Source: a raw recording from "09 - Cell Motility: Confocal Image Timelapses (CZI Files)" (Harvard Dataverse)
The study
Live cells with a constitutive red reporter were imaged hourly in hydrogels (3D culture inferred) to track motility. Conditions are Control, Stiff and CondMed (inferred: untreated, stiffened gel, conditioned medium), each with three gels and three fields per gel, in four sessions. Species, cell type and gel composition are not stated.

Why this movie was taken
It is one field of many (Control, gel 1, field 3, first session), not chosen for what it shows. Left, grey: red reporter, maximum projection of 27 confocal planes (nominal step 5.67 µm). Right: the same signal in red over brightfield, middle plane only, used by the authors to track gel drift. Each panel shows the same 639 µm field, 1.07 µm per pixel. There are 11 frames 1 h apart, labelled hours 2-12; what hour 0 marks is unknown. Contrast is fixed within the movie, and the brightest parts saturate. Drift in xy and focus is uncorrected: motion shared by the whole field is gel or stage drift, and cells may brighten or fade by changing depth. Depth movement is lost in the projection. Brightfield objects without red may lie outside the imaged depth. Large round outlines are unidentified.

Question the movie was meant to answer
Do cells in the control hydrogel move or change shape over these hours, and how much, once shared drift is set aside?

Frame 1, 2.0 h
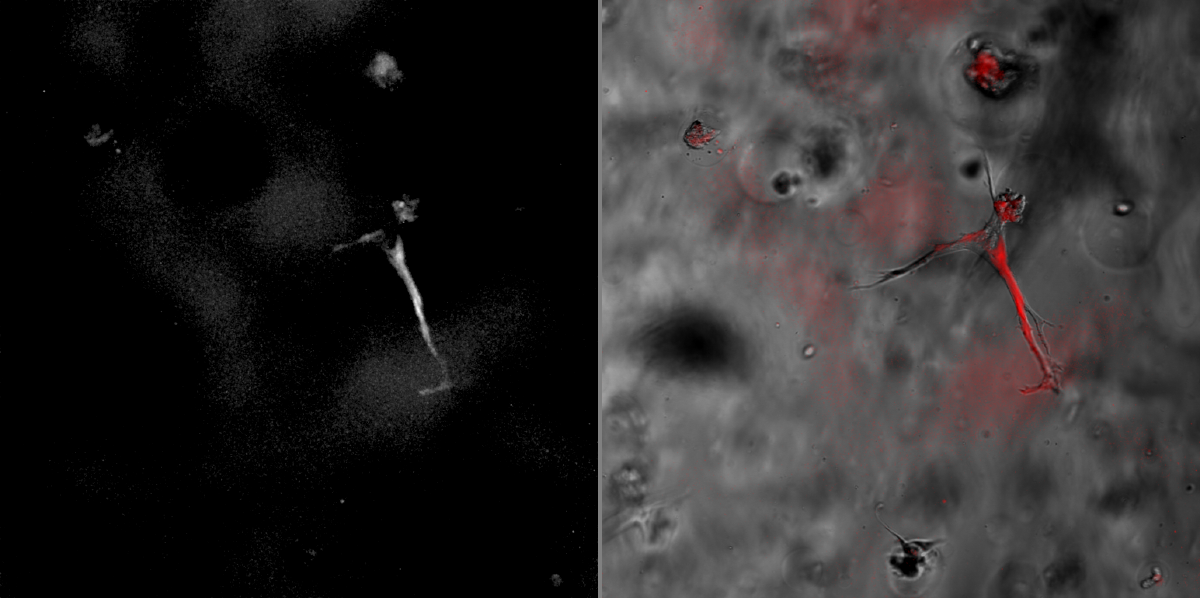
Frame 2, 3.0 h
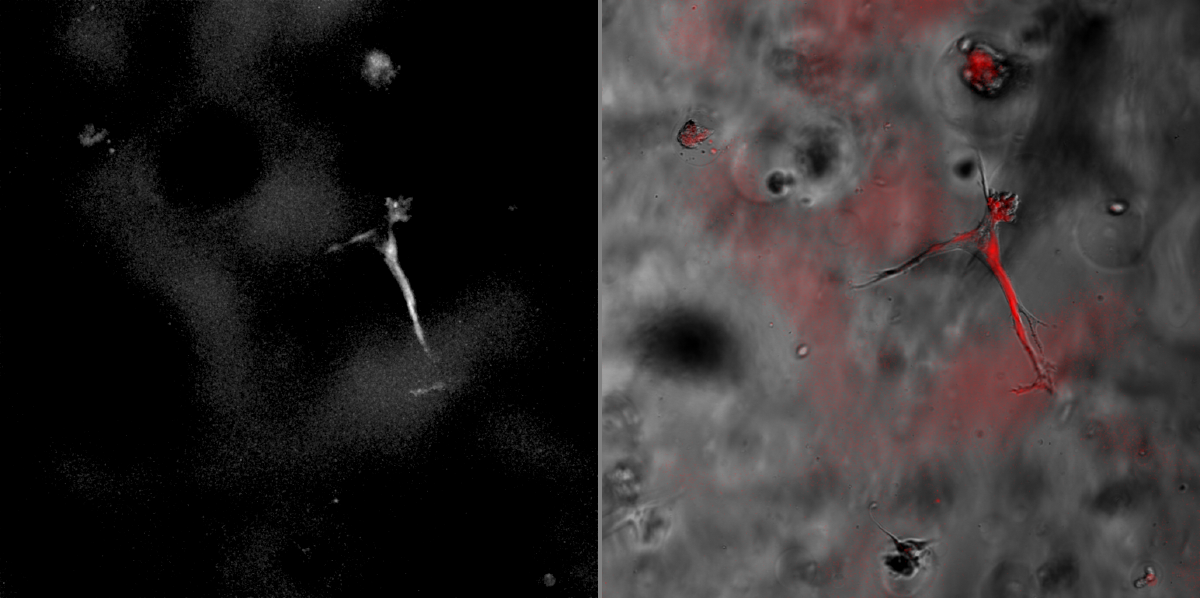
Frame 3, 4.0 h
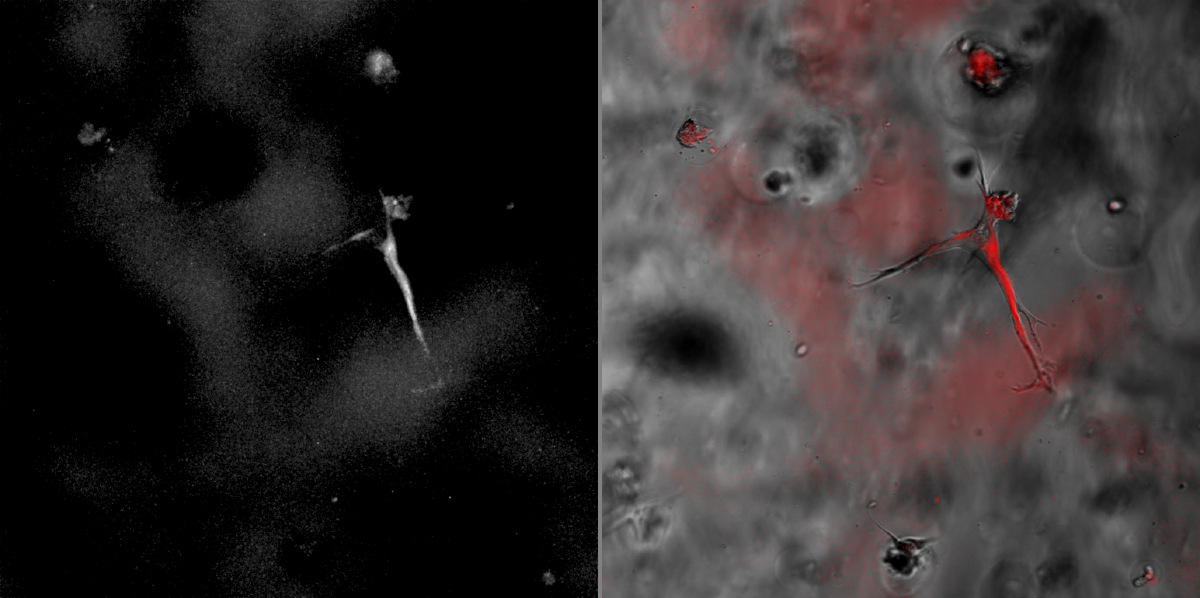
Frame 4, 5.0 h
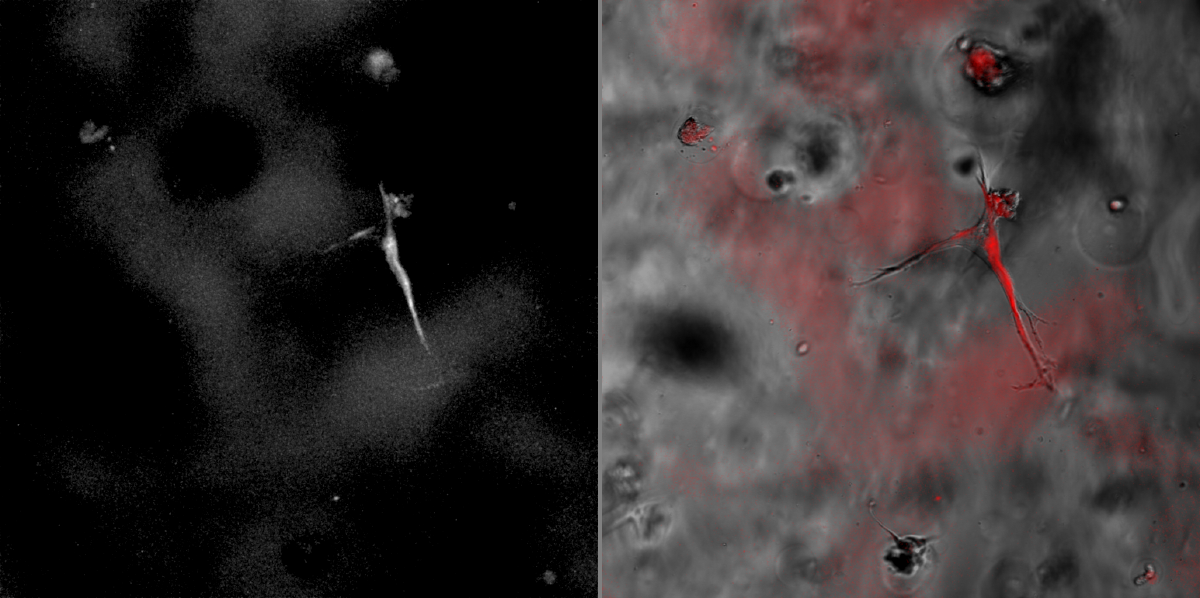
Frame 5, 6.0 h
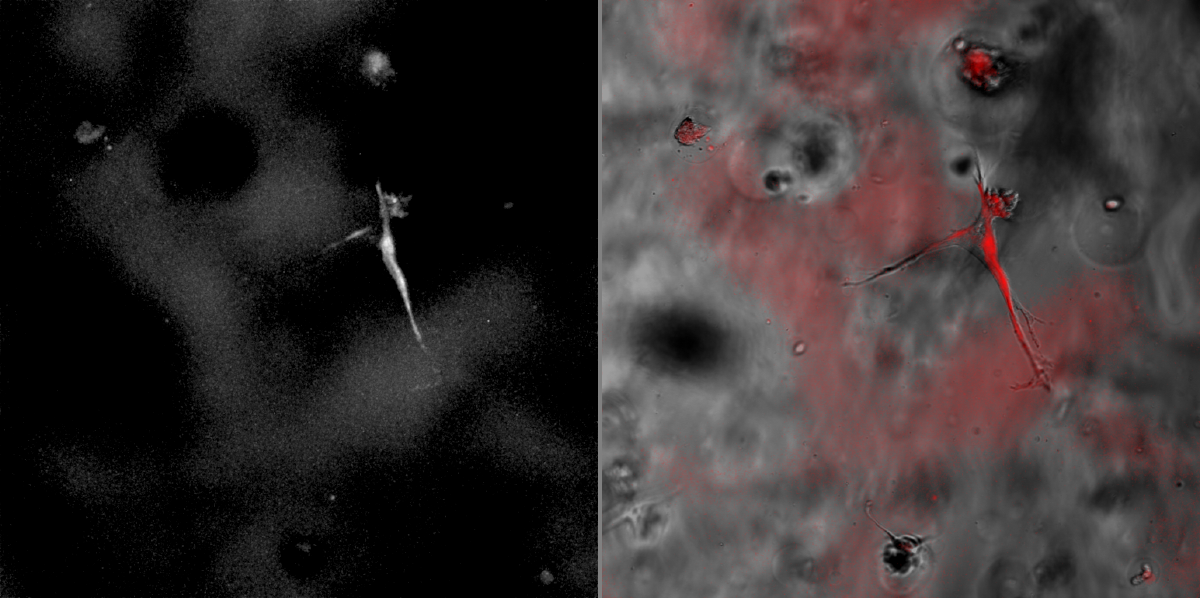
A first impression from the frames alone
The cell draws most of its contents into one end while its emptied arm stays anchored. Seen: at 2 h the reporter fills the long arm out to the branched tip. By 12 h nearly all of it sits in a short spindle beside the junction. The bright rear edge retreats about 70-75 µm, and the reporter-weighted centre shifts about 40 µm after drift is removed. Brightfield still shows the arm and branched tip in place. The change runs through both bright and dim hours, and the body stays bright while the arm empties, so bleaching or global dimming does not explain it. Established: migrating cells can move body and nucleus while their tail remains attached. Inference: this is an early phase of body translocation limited by rear release. Reversible sloshing between fixed anchors is also possible, as is slow arm withdrawal in a cell giving up its spread shape. Centroid tracking would score it as motile and tip tracking as nearly stationary, so the study's readout depends on the definition used.

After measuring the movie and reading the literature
Cell contents slide along an outline that stays
In one of six spread cells examined in untreated gels, most of the glowing signal moved about 50 micrometres along the cell and into an upper process over ten hours, while the outline and branched tip of the arm it left stayed in place.

The tests that would decide this could not be run: a z-summed signal from the raw stack, a nuclear label, and imaging past 12 h. One test went partly against the claim: total cell signal falls 32% by 12 h, more than three of four reference objects. The finding rests on one cell of six spread cells in four Control fields.

What is seen is firm. At 2 h the cell fills the lower arm, with faint reporter in its branched foot. By 12 h the signal sits in a short spindle at the junction. The rear edge retreats 73 µm, and the centroid moves 46-50 µm after drift correction, while the foot stays put to about half a micrometre. The arm's share falls every hour from 58% to 3.5%, whichever of four intensity treatments is used. The first reader missed the gain ahead: a neck and upper process, almost empty at first, end with about a fifth of the signal.

Could the projection have produced it? Partly. Maximum projection underestimates thick parts, cannot show depth, and omits signal that leaves the imaged slab; clipping and haze distort sums. In the Stiff and CondMed fields, depth drift makes a similar picture while round neighbours vanish. Here, from 2 to 7 h, the rear loses 32k units, the rest gains 29k, and the top round cell is steady. Late loss of signal may include drift.

Brightfield gives weaker support than first thought. After the red overlay is removed, the arm narrows near the body (12.0 to 5.4 px) and near the foot (8.0 to 5.0 px). The stretch between hardly narrows after 5 h, and side branches also narrow early. The outline may therefore be a thin arm, or partly a tunnel or another cell. The outer left arm thins too, which leaves room for general withdrawal.

Best reading: the cell body moves along its axis, leaving a tail or tail outline. Attachment, force, and release as the limiting step are untested.

It does not clearly repeat: 0 of 5 other movies, with one partial likeness among three Controls. These nulls are weak because the comparison test also missed the main cell.

No source paper was found, and the record reports no cell behaviour. PMC3857815, opened, already describes fibroblasts in PEG gels moving by attachment, body translocation and rear release. What remains is a practical caution: in this cell, reporter centroid and outline would score motility differently, and depth drift can imitate the pattern.

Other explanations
Mutually exclusive main explanations, beside 55% for the best one:

1. Withdrawal of arms toward the junction, no net migration: 20%. For: the outer left arm thins (9.6 to 5.2 px at red opacity 0.05). Against: the upper process fills.

2. Back-and-forth movement between fixed ends: 10%. Against: no reversal in 10 h. Imaging ends too soon to exclude it.

3. Imaging-depth drift as main cause: 12%. For: Stiff and CondMed fields look alike through drift; the top round cell ends at 41%; total signal falls 32%. Against: references hold to 7 h while the rear halves; body and upper process gain; brightfield stays sharp at tip and debris. It may add to the late loss.

4. Bleaching, dimming or display: 3%. Against: the within-cell share falls through bright and dim hours and under four intensity treatments.

A separate question, not exclusive of these: the outline left behind could be an empty gel tunnel or an unlabelled cell rather than an anchored arm, about 35%. Arm width at 170-190 px hardly changes after 5 h while its red disappears, which fits an outline not filled by this cell.

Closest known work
Nearest: PMC3857815 (opened, passages). Human dermal fibroblasts in degradable PEG hydrogel move by elongation, attachment, cell body translocation and rear release (text and Figure 3). Same: body movement along an elongated, multipolar cell in a 3D gel. Differs: known cell type, frames every 10 min, release described. Left as new here: only one further example with reporter share measured along the cell; no new mechanism.

PMC2764386 (opened, passages): fibroblasts in collagen extend and retract protrusions on the spot; net translocation rare. Supports rival 1.

PMC6863396 (opened, passages): rear retraction in 3D matrix through caveolae and RhoA; fibroblasts mostly slow and poorly polarised. Differs: fast-retracting rears.

PMC9980292 (opened, passages): lung fibroblasts in synthetic hydrogel with cancer conditioned medium; a possible relation to this dataset is inference. Transwell migration only in passages read.

PMC7463699 (abstract only): dry mass distribution and rear stabilisation in spreading fibroblasts.

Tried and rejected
Raw brightfield darkness along the arm (5.5 to 1.2) was rejected as proof because the overlay is blended with the red. Unblended brightfield shows no moving dark body, so none is claimed.

My earlier claim that side branches are unchanged was too strong: depth is steady (0.15 to 0.13), but width falls from 3.5 to 2.0 px. A sharpness box on the branches also fell, 8.1 to 4.6, though it overlaps the arm. Some early focus change is therefore possible.

The whole-mask centroid (38.7 µm) includes debris and haze. The straight-axis comparison failed on the known case, so its nulls carry little weight.

Not possible here: z-resolved sum, nuclear label, myosin or ROCK inhibition, imaging past 12 h.

